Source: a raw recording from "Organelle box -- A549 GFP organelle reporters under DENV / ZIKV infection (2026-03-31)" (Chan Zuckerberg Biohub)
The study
Live A549 human lung adenocarcinoma cells, each well carrying one GFP-tagged organelle marker, were imaged in 3D every 6 hours on a spinning-disk confocal under four conditions: two uninfected replicate wells, Dengue virus and Zika virus. The collection records organelles and label-free phase over time with and without infection.

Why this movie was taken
It is one uninfected control field, well B1, among 18 control fields with this marker (wells A1 and B1); 9 Dengue and 9 Zika fields share its layout and fixed contrast. Left panel: GFP-tagged SEC61B, a marker for endoplasmic reticulum, as a maximum projection that may not span the cells' whole depth, shown with gamma 0.7; the brightest parts can saturate. Right panel: the same field in label-free phase, one plane. Scale 0.352 µm per pixel. There are only 4 frames, at 0, 6, 12 and 18 h after the first frame, so cells can move, divide or detach unseen between them. No virus was added here, and no channel reports infection. Bleaching, drift and focus were not corrected. The field was not chosen for what it shows and may be uneventful.

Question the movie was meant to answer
How do the SEC61B signal, cell shape and cell number in uninfected cells compare across the four time points, as a reference for the infected wells?

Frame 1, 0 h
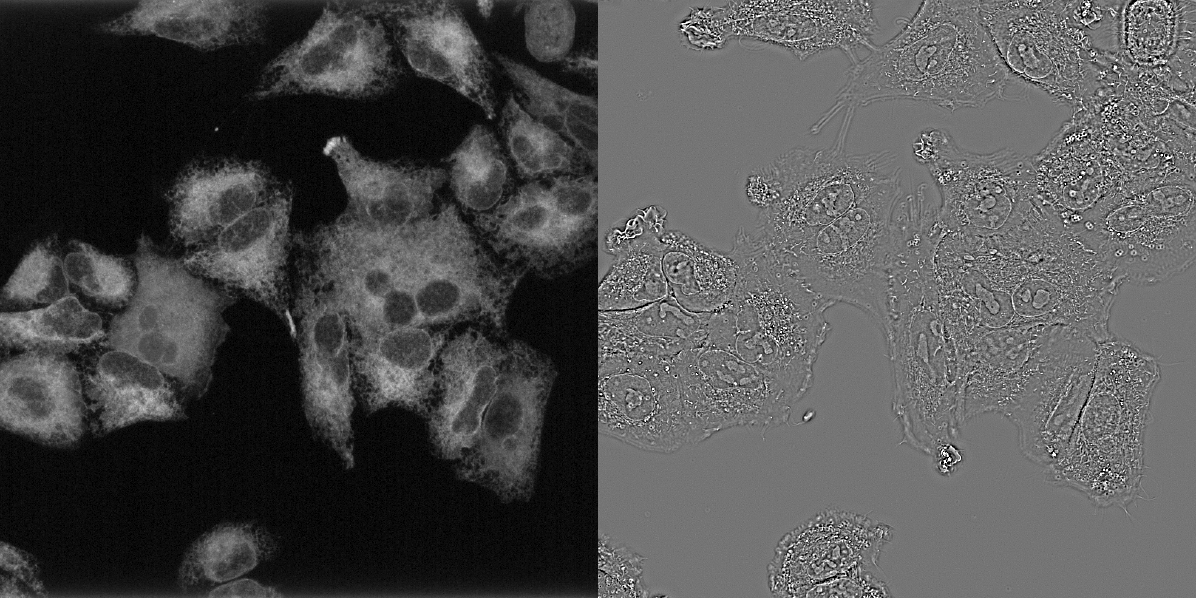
These A549 lung epithelial cells carry GFP on SEC61B, a tail-anchored subunit of the Sec61 translocon, through which new secretory and membrane proteins enter the endoplasmic reticulum (ER). The ER is continuous with the nuclear envelope, so the marker outlines nuclei and fills the cytoplasm with sheets and tubules. In other work, flaviviruses such as Zika gather these membranes into dense perinuclear replication sites (PMC10754076). Here no virus was added, so the field shows how ER, cell shape and cell number vary on their own over 18 h.

At 0 h the cells are mostly spread and adherent, in subconfluent islands with open substrate to grow or migrate into; ER-bearing cytoplasm covers a little under half the field. Most have the expected ER: dense signal near the nucleus, thinning to a lacy network at the periphery, with a faint rim around the nucleus. The control is already heterogeneous. The large central cell holds several SEC61B-poor compartments, and phase shows at least two of them as separate nuclei with nucleoli, so it is probably multinucleate, perhaps from an earlier failed division. One cell in the left island has smoother, more diffuse signal; its SEC61B-poor compartments look in phase more like lobes of one deeply indented nucleus. A compact, rounded cell at the upper right edge has evenly mottled ER, no nuclear rim and short retraction fibres, so it is probably in mitosis, although no chromosome plate shows. Perinuclear ER density and unusual nuclei therefore cannot by themselves be read as signs of infection.

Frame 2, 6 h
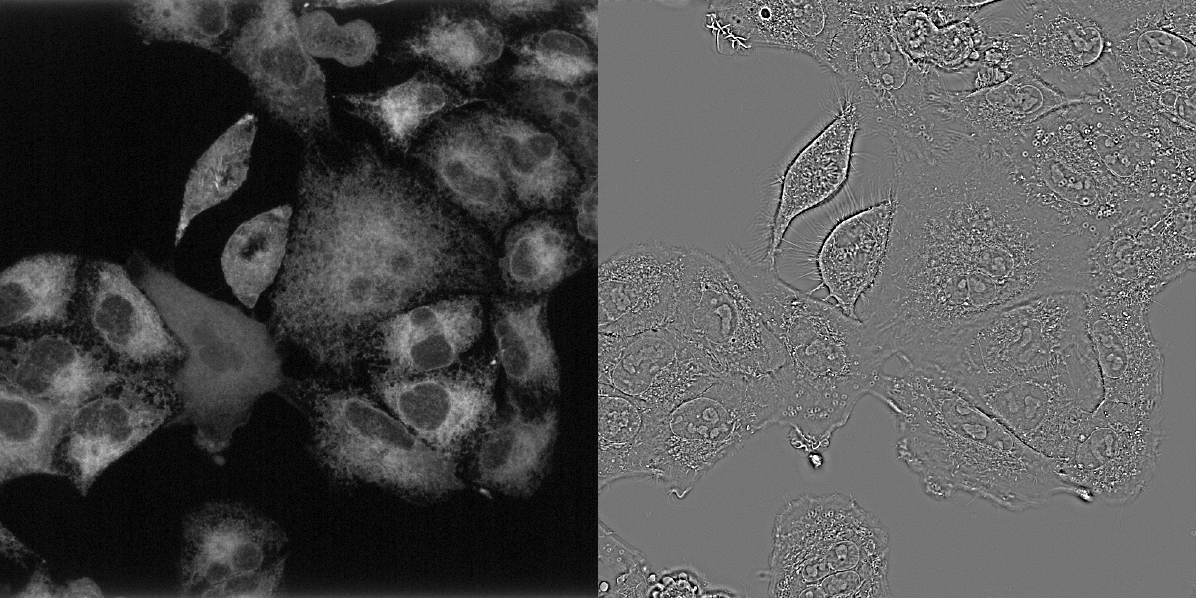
Over six hours the uninfected cells have rearranged, migrating and changing shape while most keep a dense perinuclear ER and a lacy periphery. Where a paired group of cells sat at 0 h, two narrow cells now stand apart, trailing fine retraction fibres. They are probably that pair, pulled in. Their SEC61B is compact with no nuclear rim, each has a ragged ER-poor patch, larger in one, and phase shows no nuclear outline or nucleoli in either. Loss of the nuclear envelope with chromosomes or spindle excluding ER explains this best, so both are probably in mitosis without rounding fully. Contraction under stress is less likely but not excluded.

A smooth, two-lobed cell near the top edge, with a furrow between the lobes, is probably finishing division; the earlier rounded cell is no longer identifiable, so its outcome is unknown. The large central cell, if it is the same one, has spread by about a third, from roughly 2,600 to 3,500 µm². Its ER looks dimmer and more open, but its summed SEC61B signal is nearly unchanged, so the same membrane is probably stretched over more area. The diffuse-signal cell has extended toward the central group and remains smooth around a still lobed nucleus. There is no obvious loss of cells, though a rounded, blebbing cell cut by the lower edge could be dividing or dying.

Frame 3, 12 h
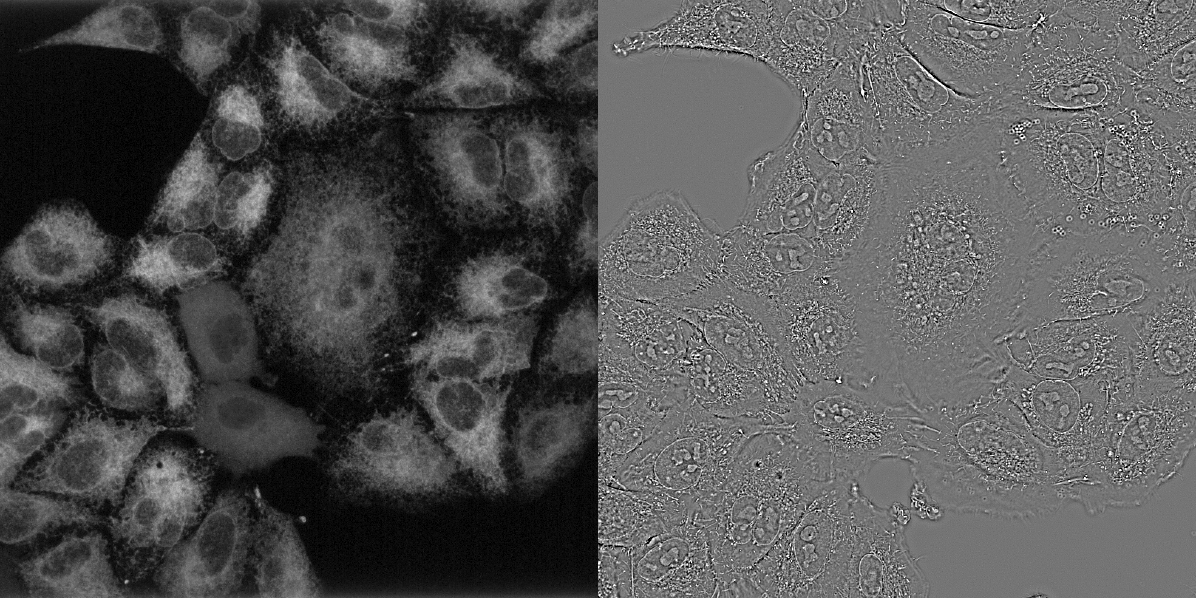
The uninfected population is growing and closing its gaps, with ER-bearing cytoplasm now over about 60% of the field, up from about half at 6 h. Where the two narrow cells stood, about four compact cells now lie together, with dense perinuclear ER and clear nuclear rims. This strengthens mitosis over stress for the earlier pair: both probably divided, then rebuilt their nuclear envelopes from ER and respread, though the divisions fell between frames. Other cells now fill the lower left, through division, migration into the field, or both.

The diffuse-signal cell has apparently divided too: two neighbours share its smooth SEC61B signal, each with a single nucleus, so the pattern seems to pass through division. Both daughters are dimmer per unit area than the parent was at 0 h, while the brightest ER in the field has not dimmed, so this lineage is probably making less of the tagged protein or losing it faster. The signal reaches the cell margin without a lacy fringe and the nuclei stand out less than in neighbours, which suggests much of the tagged protein is off the ER, perhaps as a truncated or poorly inserted fusion. Phase shows ordinary granular cytoplasm but cannot show whether the ER itself is normal.

The large central cell persists, broad and undivided, with open ER and at least two nuclei still visible. It has spread further, to about 4,300 µm², with its summed signal again unchanged. No clear cell death is visible.

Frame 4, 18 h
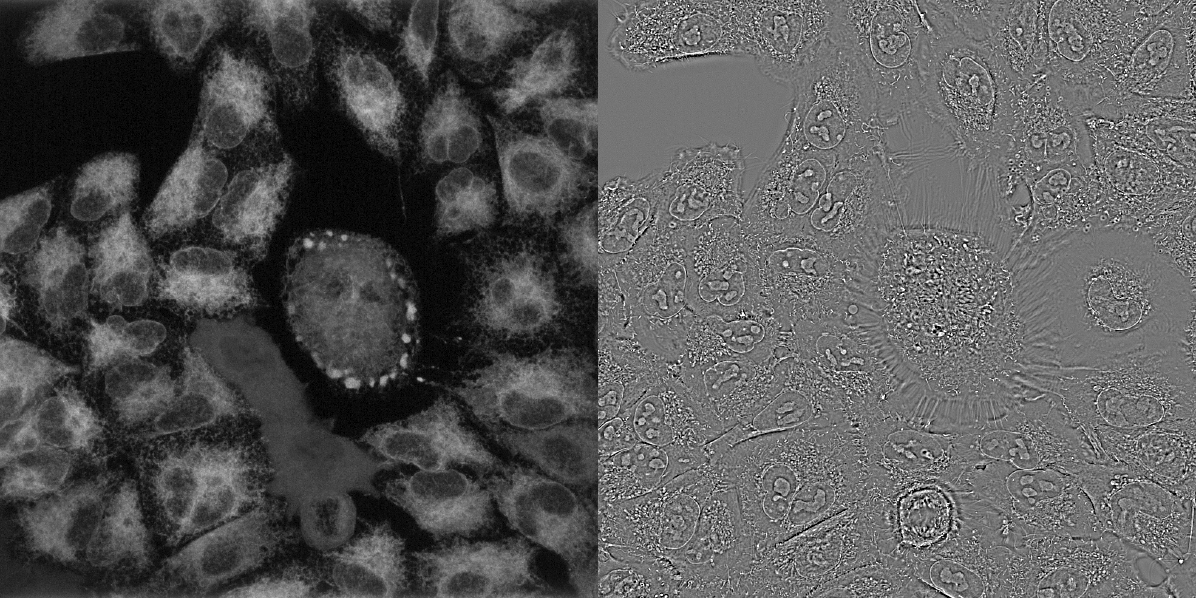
The large central cell has pulled in sharply while its neighbours keep filling the substrate. Its footprint has halved, from about 4,300 to 2,100 µm², leaving radial retraction fibres still anchored in phase across its former area. SEC61B now gathers in bright clumps around its rim, with a hazy network inside. The nuclear outlines seen at 12 h are gone in the phase plane, and two ER-poor patches flank a bright streak of ER near the centre. Together these favour nuclear envelope breakdown and entry into mitosis by an oversized, probably multinucleate cell. In a neighbouring control field of this well, a cell with the same retraction fibres, missing nucleus, paired ER-poor patches and bright ER clumps was replaced by two cells with ordinary ER by the next frame. The clumps are probably ER compacted during rounding; in other cells sheet-like ER moves to the periphery on mitotic entry (PMC13337110). Contraction under stress can also leave retraction fibres (PMC10165398), no chromosome plate is clear, and its fate is unseen.

Below it, a rounded cell with a bar-like, ER-poor centre is more convincingly in mitosis, its ER pushed toward the periphery. The diffuse-signal pair keeps its smooth SEC61B, with the boundary between the two cells no longer distinct and their combined area not increased.

Elsewhere cells fill most of the lower gap, with nuclear rims and reticular ER intact. So even uninfected wells can show bright ER clumps and abrupt retraction, which alone cannot indicate infection.

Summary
SEC61B sits in the ER membrane, which is continuous with the nuclear envelope. In most of these uninfected cells it marks nuclear rims, dense perinuclear membrane and a lacy periphery. At 0 h the cells form islands with open substrate, including one very large cell with at least two nuclei and one cell with smooth, diffuse signal. By 6 h cells have moved and changed shape: two narrow cells without nuclear rims trail retraction fibres, probably in mitosis, and a two-lobed cell is probably finishing division. By 12 h about four compact cells occupy the narrow pair's place, suggesting both divided and rebuilt their nuclear envelopes from ER. The diffuse-signal cell also appears to have become two. By 18 h cells have filled most of the lower gap, and a rounded cell is probably in mitosis. The large cell, which had spread until 12 h, has halved its footprint and lost its visible nuclei, with SEC61B clumped around its rim; it too is probably entering division. Cell identities across the 6 h gaps are inferred.

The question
The movie answers this partly. All four frames show reticular, perinuclear SEC61B in most cells. With the display gamma undone, typical signal within cells falls by about 15% from 0 to 12 h and then holds, while the brightest ER stays within a few percent and nothing saturates, so there is no large population-wide change. Spreading, bleaching and focus could all contribute to the small fall. Most cells stay spread and adherent, with transient narrowing or rounding (6 h, 18 h). ER-bearing cytoplasm grows from about 45% to 70% of the field. Cell number rises, by eye from about 25 to over 40, though migration across the field edges contributes and these are not exact counts. No clear death is visible, but a blebbing cell at the lower edge at 6 h is ambiguous and unseen losses are possible. The large cell at 18 h warns that bright ER clumps can occur without added virus. One field cannot establish the normal range or show how infected wells differ.

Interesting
1. The large cell spreads from about 2,600 to 4,300 µm² over 12 h at nearly constant summed SEC61B, then contracts. I am confident of the contraction. Mitosis of a multinucleate cell is the likelier cause, because its nuclei are no longer visible and a similar cell in a neighbouring control field was followed by two normal-looking cells; stress remains possible. DNA and tubulin labels with imaging every few minutes, plus a death dye, would separate these and show whether its several nuclei share one spindle.

2. Its bright rim clumps may be ER compacted during rounding, or ER whorls or aggregates of the tagged protein. The neighbouring field's clumped cell was followed by cells with ordinary reticular ER, which suggests clumps can be reversible. A second ER marker with electron microscopy of the same cell, and recovery after photobleaching, could tell continuous membrane from immobile aggregates.

3. The diffuse-signal cell and its apparent daughters keep smooth SEC61B, but their mean signal falls by about 40% between 0 and 18 h while the brightest ER in the field does not dim. A truncated or poorly inserted fusion that is partly cytosolic could explain the pattern, and reduced synthesis or faster loss the decline; altered ER is also possible. Persistence of the smooth pattern is fairly clear, inheritance likely, the mechanism a guess. A very dim, smooth cell also keeps its pattern in a control field from the other uninfected well. The rounded cell beside the pair at 18 h is also smooth, but mitosis could explain that. Sorting and cloning such cells, sequencing the tag, and testing GFP retention after digitonin permeabilisation would help.

